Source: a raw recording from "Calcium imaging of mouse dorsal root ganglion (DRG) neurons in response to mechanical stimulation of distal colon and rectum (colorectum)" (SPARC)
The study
The authors record dorsal root ganglion (DRG) neurons in ganglia still attached to the mouse distal colon and rectum (colorectum), to characterize afferent responses to mechanical, osmotic and inflammatory stimuli and map the responding neurons within the ganglia.

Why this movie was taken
It is one of many recordings across mice, ganglia and stimuli, not chosen for what it shows. It films a live ex vivo L6 DRG from a female, 20.1 weeks, zymosan group. VGLUT2 sensory neurons express GCaMP6f (brighter when calcium rises); widefield. The stimulus, read from the file name, is probably graded colorectal distension (15 to 60 mmHg steps); onset times are not recorded. Only a small share of the neurons serve the colon. Top: fluorescence, reduced in size. Bottom: same field, aligned, each spot's rise over its baseline relative to its surroundings (black none, white 6%), lightly smoothed in space and time; it hides field-wide changes, and focus shifts, movement or debris can light it up. Rings or crescents during shifts are probably dust. One frame in 12 was kept (175 of 2100, about 35 s, timed from this mouse's other recordings), so brief events can be missed. Scale unknown.

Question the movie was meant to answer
Do any neurons in this ganglion change their calcium signal during the recording, and if so where and when?

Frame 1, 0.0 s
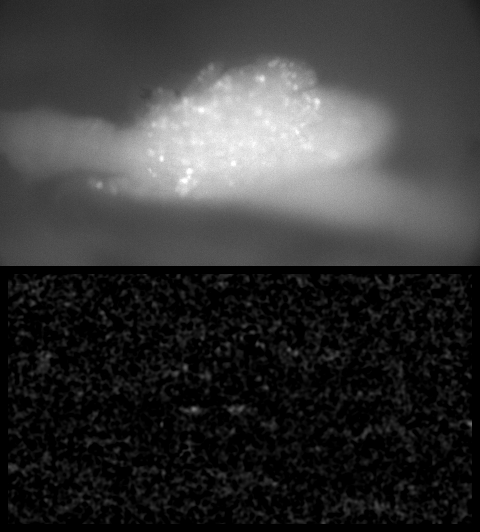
The L6 dorsal root ganglion gathers the cell bodies of sensory neurons whose axons run out to the pelvic organs and skin and back to the spinal cord, and here it appears to be at rest. Its somata form a rounded swelling crowded with small bright cells, and paler, blurred trunks, presumably roots and spinal nerve, extend from either side.

Each neuron is pseudounipolar: one stem axon splits into a peripheral and a central branch. When the colon wall stretches, mechanosensitive endings depolarize and fire. Spikes travelling toward the cord also invade the soma, where voltage-gated calcium channels open and GCaMP6f brightens. Distension, if that is the stimulus, should therefore recruit a few scattered colonic afferents, with higher-threshold cells joining at higher pressures. In other work, colonic zymosan sensitizes such afferents, so responses here may be exaggerated.

The steadily bright somata do not by themselves indicate firing; they could express more GCaMP6f, hold more resting calcium, lie closer to focus or be damaged. The rise map is almost all low-level noise. Two faint, sideways-stretched patches lie over the middle of the ganglion, but their shape fits slight tissue movement as well as calcium entry, so no neuron can yet be called active.

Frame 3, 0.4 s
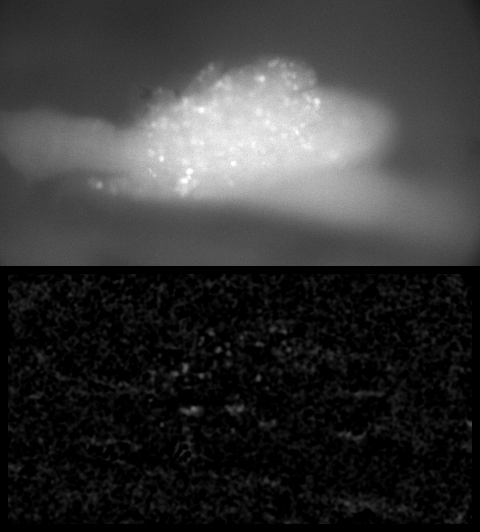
The ganglion still looks quiet: no neuron shows a clear calcium transient over these 0.4 s, and the somata keep the same brightness and arrangement. A loose group of soma-sized spots now stands out faintly in the upper and middle ganglion, but several were already present at the start and mainly become easier to see as the background noise falls, probably because temporal smoothing has fewer frames to average at the start.

Calcium entry driven by a spike burst should lift an individual soma within a few hundred milliseconds and then decay more slowly. These cells instead stay weakly raised together, as do the two stretched patches. Faint lines and a crescent over the neuron-poor tissue beside the ganglion persist too, favouring a small difference in focus or position from the baseline. Slightly higher resting calcium in some neurons remains possible, but recruitment by distension is not shown.

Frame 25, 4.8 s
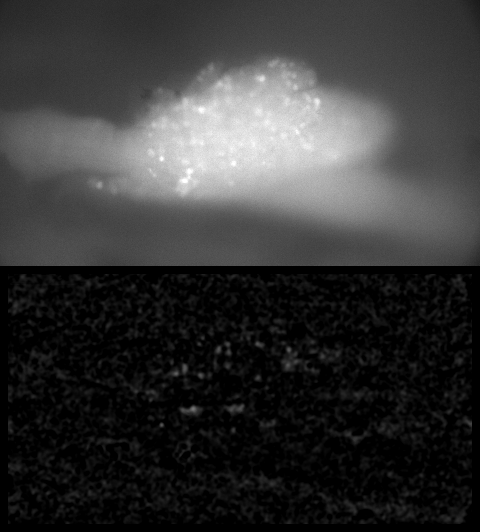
One neuron, or a tight group, in the upper ganglion, a little inward from the shoulder that borders the paler nerve trunk, may be starting to take up calcium. A hazy patch strengthens there at about 4.0 s and stays up through 4.8 s, while the two stretched patches and most spotted somata hardly change and the ganglion does not measurably move. A local rise in still tissue fits spikes invading a soma better than movement, which should also alter neighbouring edges. Its blurred outline would suit a cell below the focal plane, its light scattered by overlying somata.

The rise is only 1 to 2%, little above the flicker, so this is a candidate, not an established response. A fainter patch farther toward the trunk strengthens around 1.2 to 1.8 s, weakens, then returns weakly; that is close to flicker. If the hazy signal is neuronal, it could reflect a distension-sensitive afferent or spontaneous firing, and without an onset time these cannot be separated. The rest of the ganglion remains quiet.

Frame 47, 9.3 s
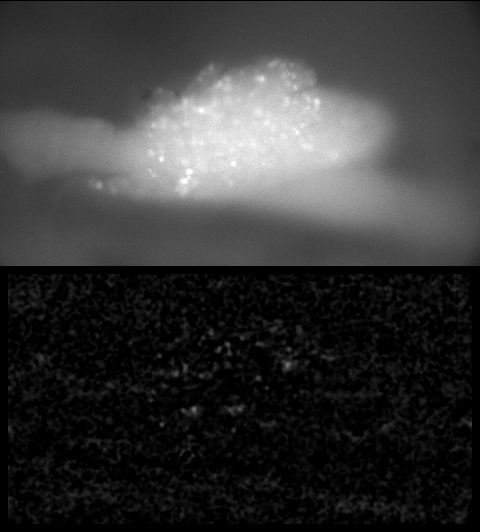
A neuron near the upper edge of the ganglion probably begins to take up calcium. Its soma brightens from about 5.8 s and stays raised by roughly 2-3% through 9.3 s, the largest local rise in the field, though faint enough to be lost among the speckled somata. From about 5.6 s the ganglion also creeps by a small fraction of a soma width. The edge changes this causes elsewhere are about half as strong, so calcium entry explains this soma better. In earlier work with this preparation the colorectum was distended in 5 s steps of 15, 30, 45 and 60 mmHg (PMC6513768). A low first step that barely tugs the nerve could explain both creep and firing, but no pressure is logged here.

The hazy candidate inward from the shoulder does not hold its rise. It weakens by 5.6 s, swells again near 6.6 and 8.2 s, and is back at 9.3 s as a more compact spot at the same place, never above about 2%. Because it started before the ganglion crept, intermittent spontaneous firing is as likely as a response to stretch. GCaMP6f in DRG somata usually recovers within 1 to 2 s (PMC6513768), so separate bouts could show in this way.

The two stretched patches and the other somata remain nearly constant, fitting a fixed offset from baseline rather than recruitment.

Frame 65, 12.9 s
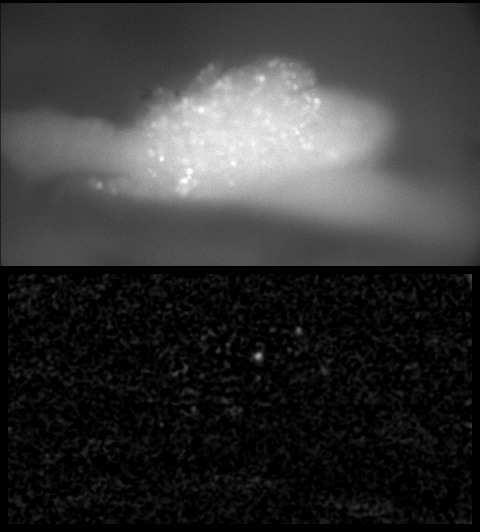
One neuron in the upper middle of the ganglion probably starts taking up calcium just before 12.9 s. Its compact soma is still dark at 12.1 s, rises by 12.5 s and reaches about 4% at 12.9 s, the strongest rise so far. Rapid onset confined to one cell fits a spike burst opening the soma's calcium channels. The upper-edge neuron had fallen most of the way back by about 11 s, as the ganglion crept back to rest; it now rises again to about 3% and is probably a second responder.

The preparation shifts by nearly half a soma width, starting at about 12.1 s and so slightly ahead of the upper-middle rise. Movement could carry a bright cell across its baseline position, so persistence and decay of the spots will be the test. A stronger distension step that tugs the nerve and then fires colonic endings would give this order, but that is a guess. The two stretched patches and most speckled somata fade abruptly with the shift, strengthening the view that they were positional offsets. The hazy candidate sinks into the flicker by 10.5 s and remains unproven.

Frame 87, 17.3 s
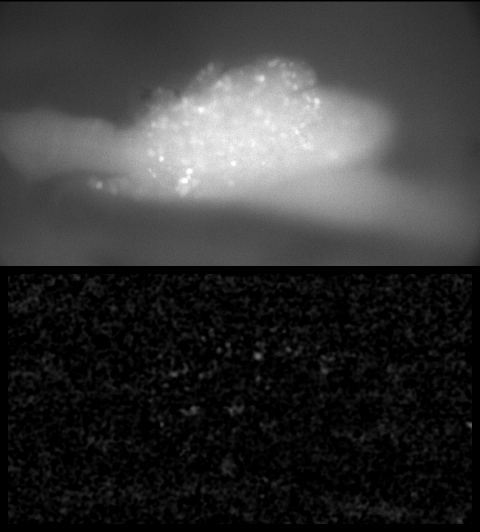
The first neuron now looks like a genuine, though small, calcium transient. Its soma stays raised after the rapid onset near 12.5 s, weakens over the next 2 to 3 s, and a remnant of about 2-3% is still visible at 17.3 s. Because it declines while the ganglion stays displaced, and outlasts the return of the stretched patches and speckled somata that mark the original position, movement alone explains it poorly. A spike burst followed by sparse continued firing fits better.

Two other somata behave much the same. The upper-edge neuron strengthens by 13.7 s to about 4-5% and holds. A neuron at the shoulder beside the trunk builds from about 12.9 s through 14.3 s and is brightest around 16 s, at about 3%. Their staggered rise could reflect afferents recruited at different thresholds or rates. The tissue slides back at 16.9 to 17.3 s, about 5 s after it moved, which matches the length of one distension step in earlier work (PMC6513768). The shoulder soma keeps about half its rise at that moment, as slow calcium clearance would, whereas most of the upper-edge signal is lost so abruptly that part of it may have been positional.

A fourth, fainter spot near 14.3 s sits where the hazy patch appeared at 4.8 and 9.3 s, so that cell may be firing intermittently; it is still not established.

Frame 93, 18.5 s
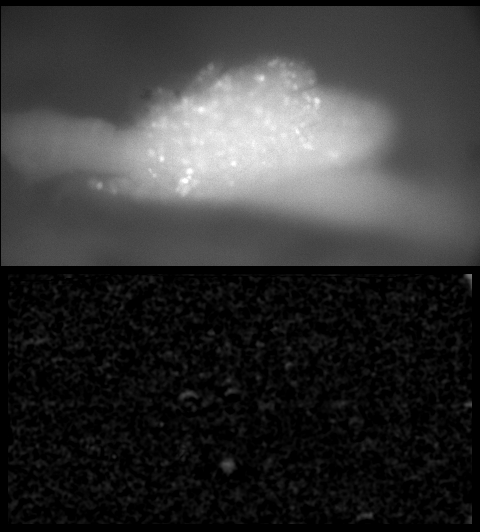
A possible further responding neuron, or a tight group, emerges near the lower margin of the ganglion while the first neuron finishes its transient. The new patch starts around 17.1 s, as the ganglion settles back, and strengthens gradually to about 2% by 18.5 s. When the ganglion then slides again by more than half a soma width, the patch travels with the tissue, so neither movement nor dust fixed in the optics is the simplest cause. Slow build-up would suit sustained low-rate firing, with calcium entering faster than the soma clears it. The patch is about twice as broad as the in-focus somata and sometimes ring-like, fitting a deep, blurred cell or group, though debris lying on the ganglion is not excluded.

The first neuron fades towards background by about 18 s, before this shift, which supports genuine calcium recovery over roughly 5 s. The shoulder and upper-edge somata are also back near baseline. The speckled somata fade together only as the tissue moves, so their signals again look positional. The two stretched patches become arcs on their opposite edges; they are better explained as dust shadows than as tissue or neurons.

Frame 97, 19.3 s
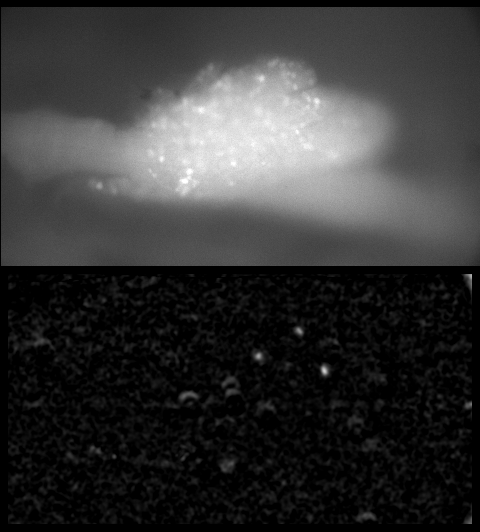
At least three separate neurons now appear to take up calcium almost together, the clearest sign of recruitment so far. One lies in the upper middle of the ganglion, one near the upper edge and one at the shoulder beside the trunk. Traces appear at 18.7 s, within about 0.2 s of the tissue shift, then all three brighten steadily to 19.3 s, reaching about 4-5%, with the shoulder cell strongest. These are the sites of the three earlier spots, so the same afferents are probably firing again.

Near-synchronous rises in scattered somata suggest a shared input, perhaps a stronger distension step that also tugs on the ganglion, which now lies about one soma width from rest. Movement remains a concern: the dust arcs strengthen too, and the shoulder signal begins as a thin crescent. Yet it fills into a compact spot, while most equally bright somata do not light up, favouring selective calcium entry.

The lower-margin patch peaks around 18.7 s and then begins to dim while staying in place on the tissue. It does not behave like the optical dust, so a deep cell or a cluster recovering from slow firing remains possible.

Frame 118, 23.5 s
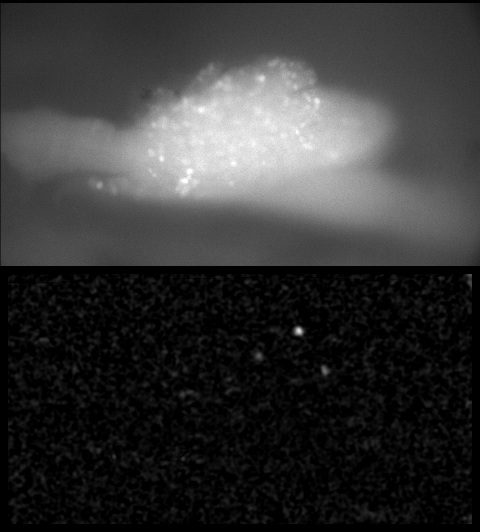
Three neurons are now well supported as responders, and they follow different calcium time courses. The shoulder cell stays near 5% until about 20.9 s and then declines. The upper-middle cell climbs to about 4% near 20.7 s, dips and partly recovers by 22.7 s. The upper-edge cell holds near 5% and then keeps building from 21.3 s to a maximum of about 8% at 22.9 s. A shared movement should not make one soma rise as another falls. At 23.5 s the ganglion shifts back and the dust arcs nearly vanish, yet all three somata remain raised, the upper-edge one still strongly.

The ganglion stayed displaced for about 5 s, as it did in the previous bout, which matches the 5 s pressure steps used in earlier work (PMC6513768). If distension is driving these cells, the shoulder cell is adapting under maintained stretch, while the upper-edge afferent fires harder late in the step. The return shift would then mark release of pressure, but no pressure was logged.

The lower-margin patch fades to near background by about 22 s while the arcs persist, as slow calcium recovery in a deep cell would; drifting debris is not excluded.

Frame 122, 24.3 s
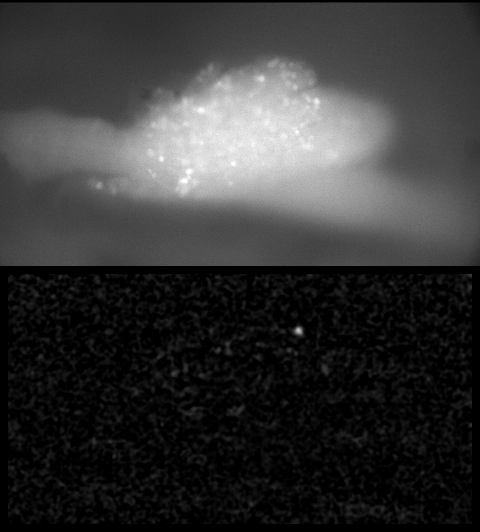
The three responding neurons are now separating, with two clearing their calcium while the upper-edge cell holds on to most of its rise. The upper-middle soma sinks into the flicker by about 23.9 s and the shoulder soma fades steadily to a trace by 24.3 s, whereas the upper-edge soma stays compact at roughly 5%, only slightly dimmer by the end. Firing has probably stopped or become sparse in the first two, so pumps and buffers are outpacing calcium entry. The third may still be firing, or it may have begun its decay later and from a higher peak.

The upper-edge signal was doubtful at 17.3 s because it vanished when the tissue shifted back; this time it survives the return, strongly favouring real calcium. The upper-middle cell's final drop is less clean, since it follows that shift closely. The stretched patches and some speckling return faintly, as expected from position. No new neuron is recruited.

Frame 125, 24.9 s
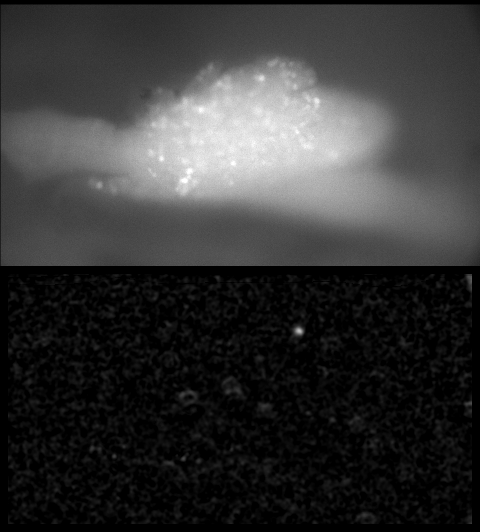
The upper-edge neuron is holding its calcium up rather than clearing it promptly. After losing about a third of its maximum, its soma stays compact at roughly 5% from 24.3 to 24.9 s, about 2 s after that maximum, while the shoulder cell's last trace sinks into the flicker by 24.9 s. That weakens my suggestion that this cell had merely begun the same decay later. GCaMP6f in DRG somata usually recovers within 1 to 2 s (PMC6513768), so continued sparse firing, with entry roughly balanced by pumping, is the simplest explanation. With large calcium loads, mitochondrial uptake and later release can also slow recovery in these somata (uptake: PMC6709205), and the movie cannot separate the two.

The ganglion shifts again at 24.9 s, and faint rings and patches appear together over its middle, probably displaced dust rather than newly recruited neurons. The upper-edge signal passes through the shift essentially unchanged, further supporting real calcium. The shoulder and upper-middle cells have not relit so far.

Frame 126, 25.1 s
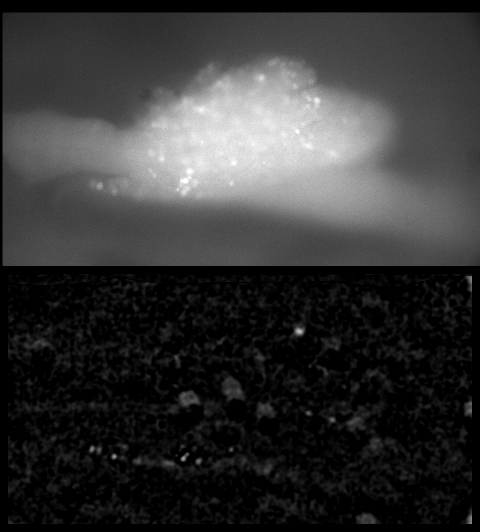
The ganglion is being moved bodily, and no new neuron can be called active. Within 0.2 s its tissue shifts much further than before: the patches over the middle fill in and gain dark partners on one side, as fixed dust shadows would if the tissue slid beneath them.

Several small somata along the lower margin and near the trunk brighten together. The lower cells also look crisper while many in the upper and middle ganglion blur, so the ganglion has probably tilted or moved in depth, bringing the lower cells into focus. Simultaneous firing there is possible, but would not explain the blurring elsewhere. A pull through the attached nerve, perhaps from a colonic distension step, could move the tissue this way, though that is a guess.

The upper-edge neuron stays raised at roughly 5%, about as before, so its calcium probably remains elevated, although defocus now makes its exact level less trustworthy. The shoulder and upper-middle cells show no clear renewed rise.

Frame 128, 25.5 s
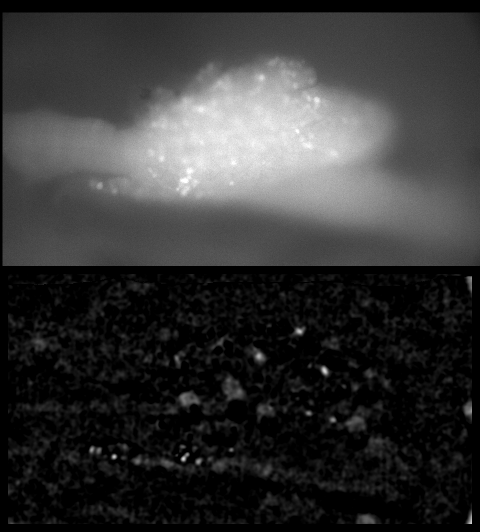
The upper-middle and shoulder neurons are firing again, just after the ganglion was pulled to its new position. From bare traces at 25.1 s, both somata brighten through 25.3 s to roughly 4% and 5% at 25.5 s, the shoulder cell again filling in from a thin crescent. Meanwhile the dust patches and the crisp lower somata barely change, so the tissue has largely settled and movement poorly explains two selective rises. Renewed calcium entry during spike bursts fits better, lagging the shift by 0.2 to 0.4 s.

This is the third time this pair has risen soon after the ganglion was displaced, after 12.1 and 18.5 s, and each displacement has been larger than the last. A graded series of distension steps, each tugging the nerve harder and then exciting colonic endings, would give this order, though the pressure is not recorded. The upper-edge neuron holds its level near 5-6% and does not add to it; it peaked late in the previous bout, so it may lag again.

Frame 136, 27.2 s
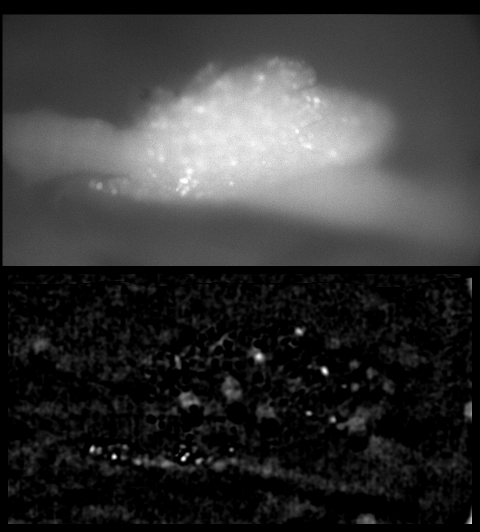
The upper-middle and shoulder neurons carry this bout to a peak and then begin to lose calcium while the ganglion stays displaced. Both somata reach about 6-7% at 26.1 to 26.4 s, and both have eased to roughly 5-5.5% by 27.2 s; the shoulder cell looks steadier only because it sits at the map's 6% ceiling. The dust patches and crisp lower-margin somata stay put or creep slightly further, so the tissue has not relaxed, and two somata falling under held displacement are best explained by calcium. Entry is probably already slipping behind clearance. Slowly adapting afferents would behave this way under maintained stretch, firing hardest at the onset and less as the wall is held; slow clearance after an initial burst could look similar over these 1.7 s.

The upper-edge neuron stays near 5% without a second climb, so the lagging recruitment I suggested has not appeared yet. A few faint spots near the shoulder become slightly clearer late in the interval, but at about 2% they could be slow focus drift rather than new responders.

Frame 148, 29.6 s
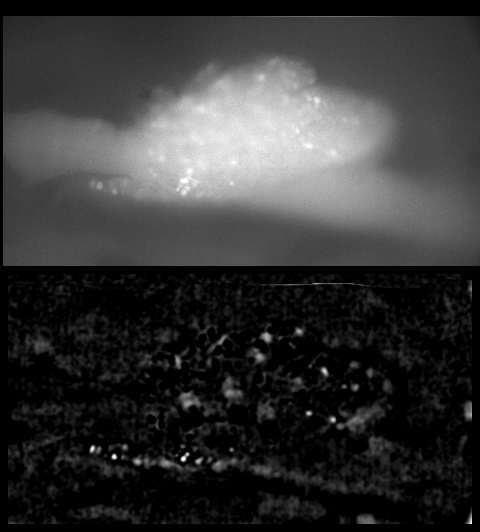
A fourth neuron probably joins the response, just beyond the upper-middle cell toward the upper edge, as its neighbour recovers. It shows only a trace at 28.4 to 28.8 s, then brightens through 29.2 s into a compact soma at roughly 4-5% at 29.6 s. The dust patches and lower-margin somata hold steady, so displacement alone explains it poorly, though a local focus change is possible until it persists or decays.

The upper-middle neuron loses much of its rise by 28.4 s, then lingers near 3%; the shoulder cell also dims, more slowly. Since the ganglion has not shifted back, their firing has probably slowed despite the continued displacement, and if stretch is maintained this is adaptation. The late recruit could be a slower or higher-threshold colonic afferent, one that needs several seconds of the strongest stretch so far, but pressure is unknown. The upper-edge neuron rises very slightly to about 6% near 28.6 s and then weakens, which is too small to call a second climb.

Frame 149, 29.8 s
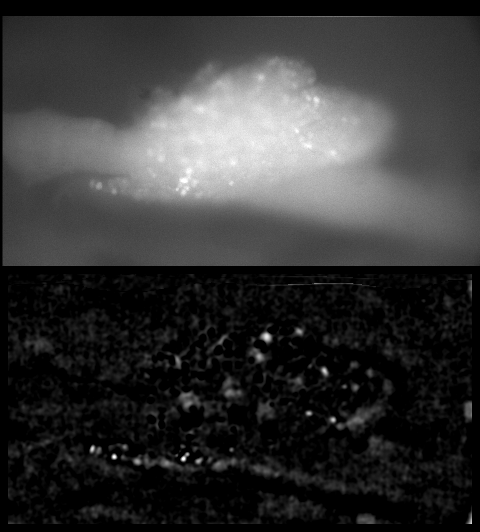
The fourth neuron is still taking up calcium. Over 0.2 s its soma, between the upper-middle and upper-edge cells, climbs from roughly 4% to 5% or slightly more and becomes fuller and rounder, so its rise has continued for about a second since the trace at 28.8 s. The dark partner beside it, a probable leftover of displacement, does not deepen, and the dust patches and crisp lower-margin somata stay put. Movement would be expected to change these too, so selective calcium entry is now better supported, although decay has yet to be seen.

A climb this gradual probably reflects a train of spikes adding calcium faster than the soma clears it, rather than one brief burst, though temporal smoothing also softens the onset.

The upper-middle, shoulder and upper-edge neurons hold nearly steady, so this cell is recruited alone. If the colon is still distended, it may be a late-responding afferent; spontaneous firing remains possible.

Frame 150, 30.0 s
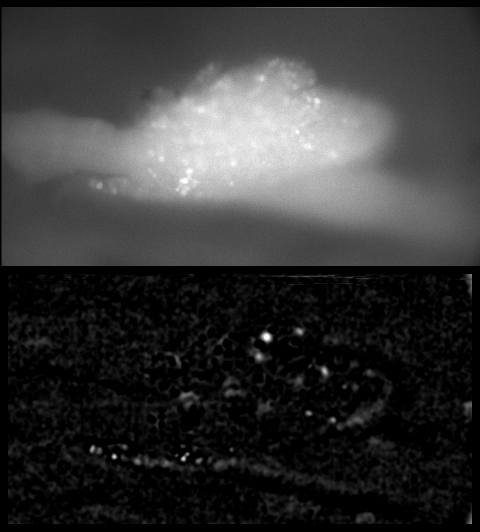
The fourth neuron keeps taking up calcium while the ganglion starts to move back, which makes it the most convincing of the late responders. Its soma rises from about 5% to near the 6% ceiling in 0.2 s, whereas the signals tied to displacement weaken together: the dust patches, the lower-margin somata and the band along the trunk all fade, and some somata near the trunk lose their crispness. A soma carried by the same movement should have faded with them, so calcium entry is the better explanation, and my reservation about a local focus change now carries less weight.

The cell is probably still firing, or has only just stopped. If the movement marks release of a distension step, its peak could reflect late spikes during the stretch or a response to the release itself, but the pressure is unknown. The upper-middle and upper-edge neurons hold roughly steady and the shoulder cell dims slightly, so none of them joins this rise.

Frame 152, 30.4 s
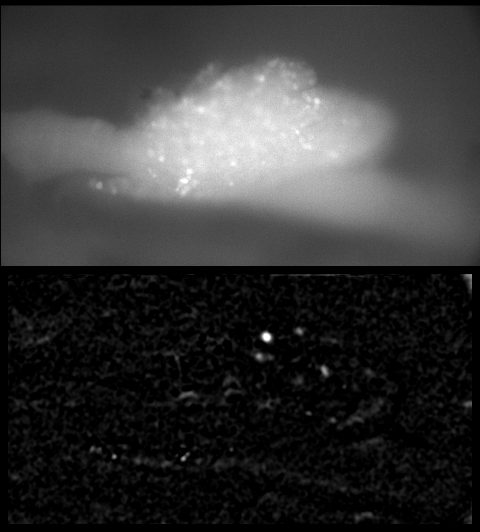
The fourth neuron is still gaining calcium as the ganglion slides most of the way back, so its signal now separates cleanly from movement. Its soma saturates the map at 6% by 30.2 s, but the fluorescence itself keeps climbing, to about 9-10% by 30.4 s. Meanwhile the lower-margin somata, the band along the trunk and the dust patches fade steadily, and the dark partner beside the fourth neuron shrinks. Those lower cells were therefore brightened by position or focus, not by firing.

The upper-middle and shoulder neurons keep modest rises of roughly 3-4%, and the upper-edge cell dims slightly. All three survive the return, which suggests calcium still being cleared, or sparse firing. The ganglion had been held displaced for nearly 5 s, like the earlier bouts, so this return probably marks the end of a distension step, although pressure is not logged. If so, the fourth neuron goes on firing for at least a few tenths of a second after release, an after-discharge or a response to the release itself.

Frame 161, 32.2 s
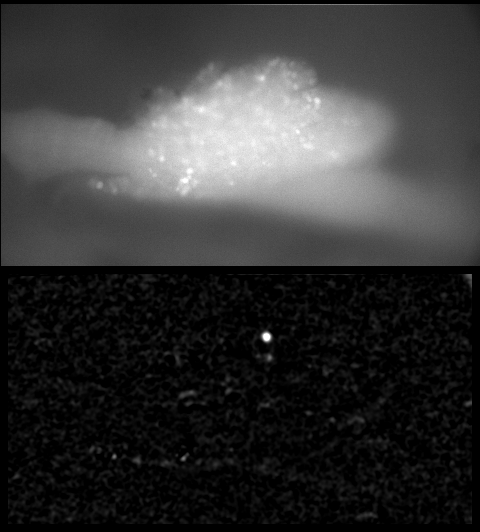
The first three responders finish clearing their calcium while the fourth neuron stays fully raised, so recovery is now cell-specific. The upper-edge soma falls to about 2% by 31.0 s and then toward the flicker, ending a rise that had lasted since 18.7 s. The shoulder soma dims more gradually and is barely detectable at 32.2 s. Firing has probably stopped or become very sparse in both, letting pumps and buffers win, although the last of the ganglion's return may account for part of the early drop.

The upper-middle soma fades on a similar course, but a small spot just beside it strengthens from below 2% at 30.4 s to about 3% at 32.2 s. The ganglion is almost still by then, and this spot was dark when the tissue lay at the same place around 15 s, so a fifth neuron, firing weakly after the displacement ends, is more likely than a positional edge.

The fourth neuron has levelled off at about 11%, well above the map's ceiling, and shows no decline about 2 s after the ganglion slid back. If that return marked release of distension, continued discharge or slow calcium clearance must be sustaining it; spontaneous firing independent of the colon also fits.

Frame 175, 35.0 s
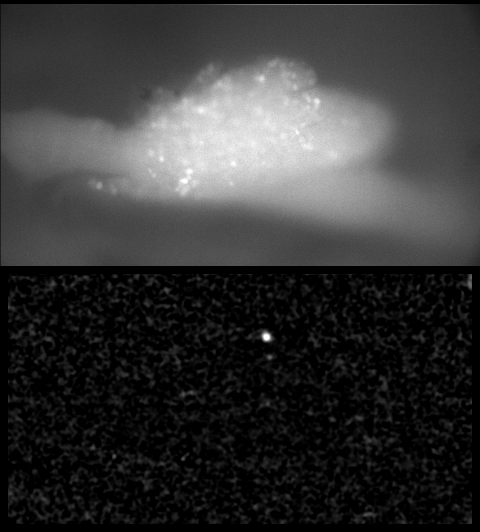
The fourth neuron ends the recording with its calcium still high but starting to recover. Its soma stays near 11% until about 33.4 s and then falls to about 9% by 35.0 s, a decline the map's 6% ceiling largely hides, so clearance is beginning to win about 5 s after the ganglion slid back. Continued firing that is now slowing is the simplest explanation for so long a hold. Slow handling of a large calcium load, partly by mitochondria, is another (PMC6709205).

The small soma beside the upper-middle cell peaks near 33 s at about 3.5% and eases to about 2.5%, a rise and fall in nearly still tissue that supports a weak fifth responder. The upper-middle, shoulder and upper-edge neurons are at or near baseline, and no other soma lights up.

Overall, four scattered neurons responded and a fifth probably did. Three of them rose with successive displacements of the ganglion, each held for about 5 s, and the fourth only late in the largest. That pattern is what a small colonic afferent population should show during 5 s distension steps of rising pressure, the published protocol for this preparation (PMC6513768), although the pressure itself was not logged.

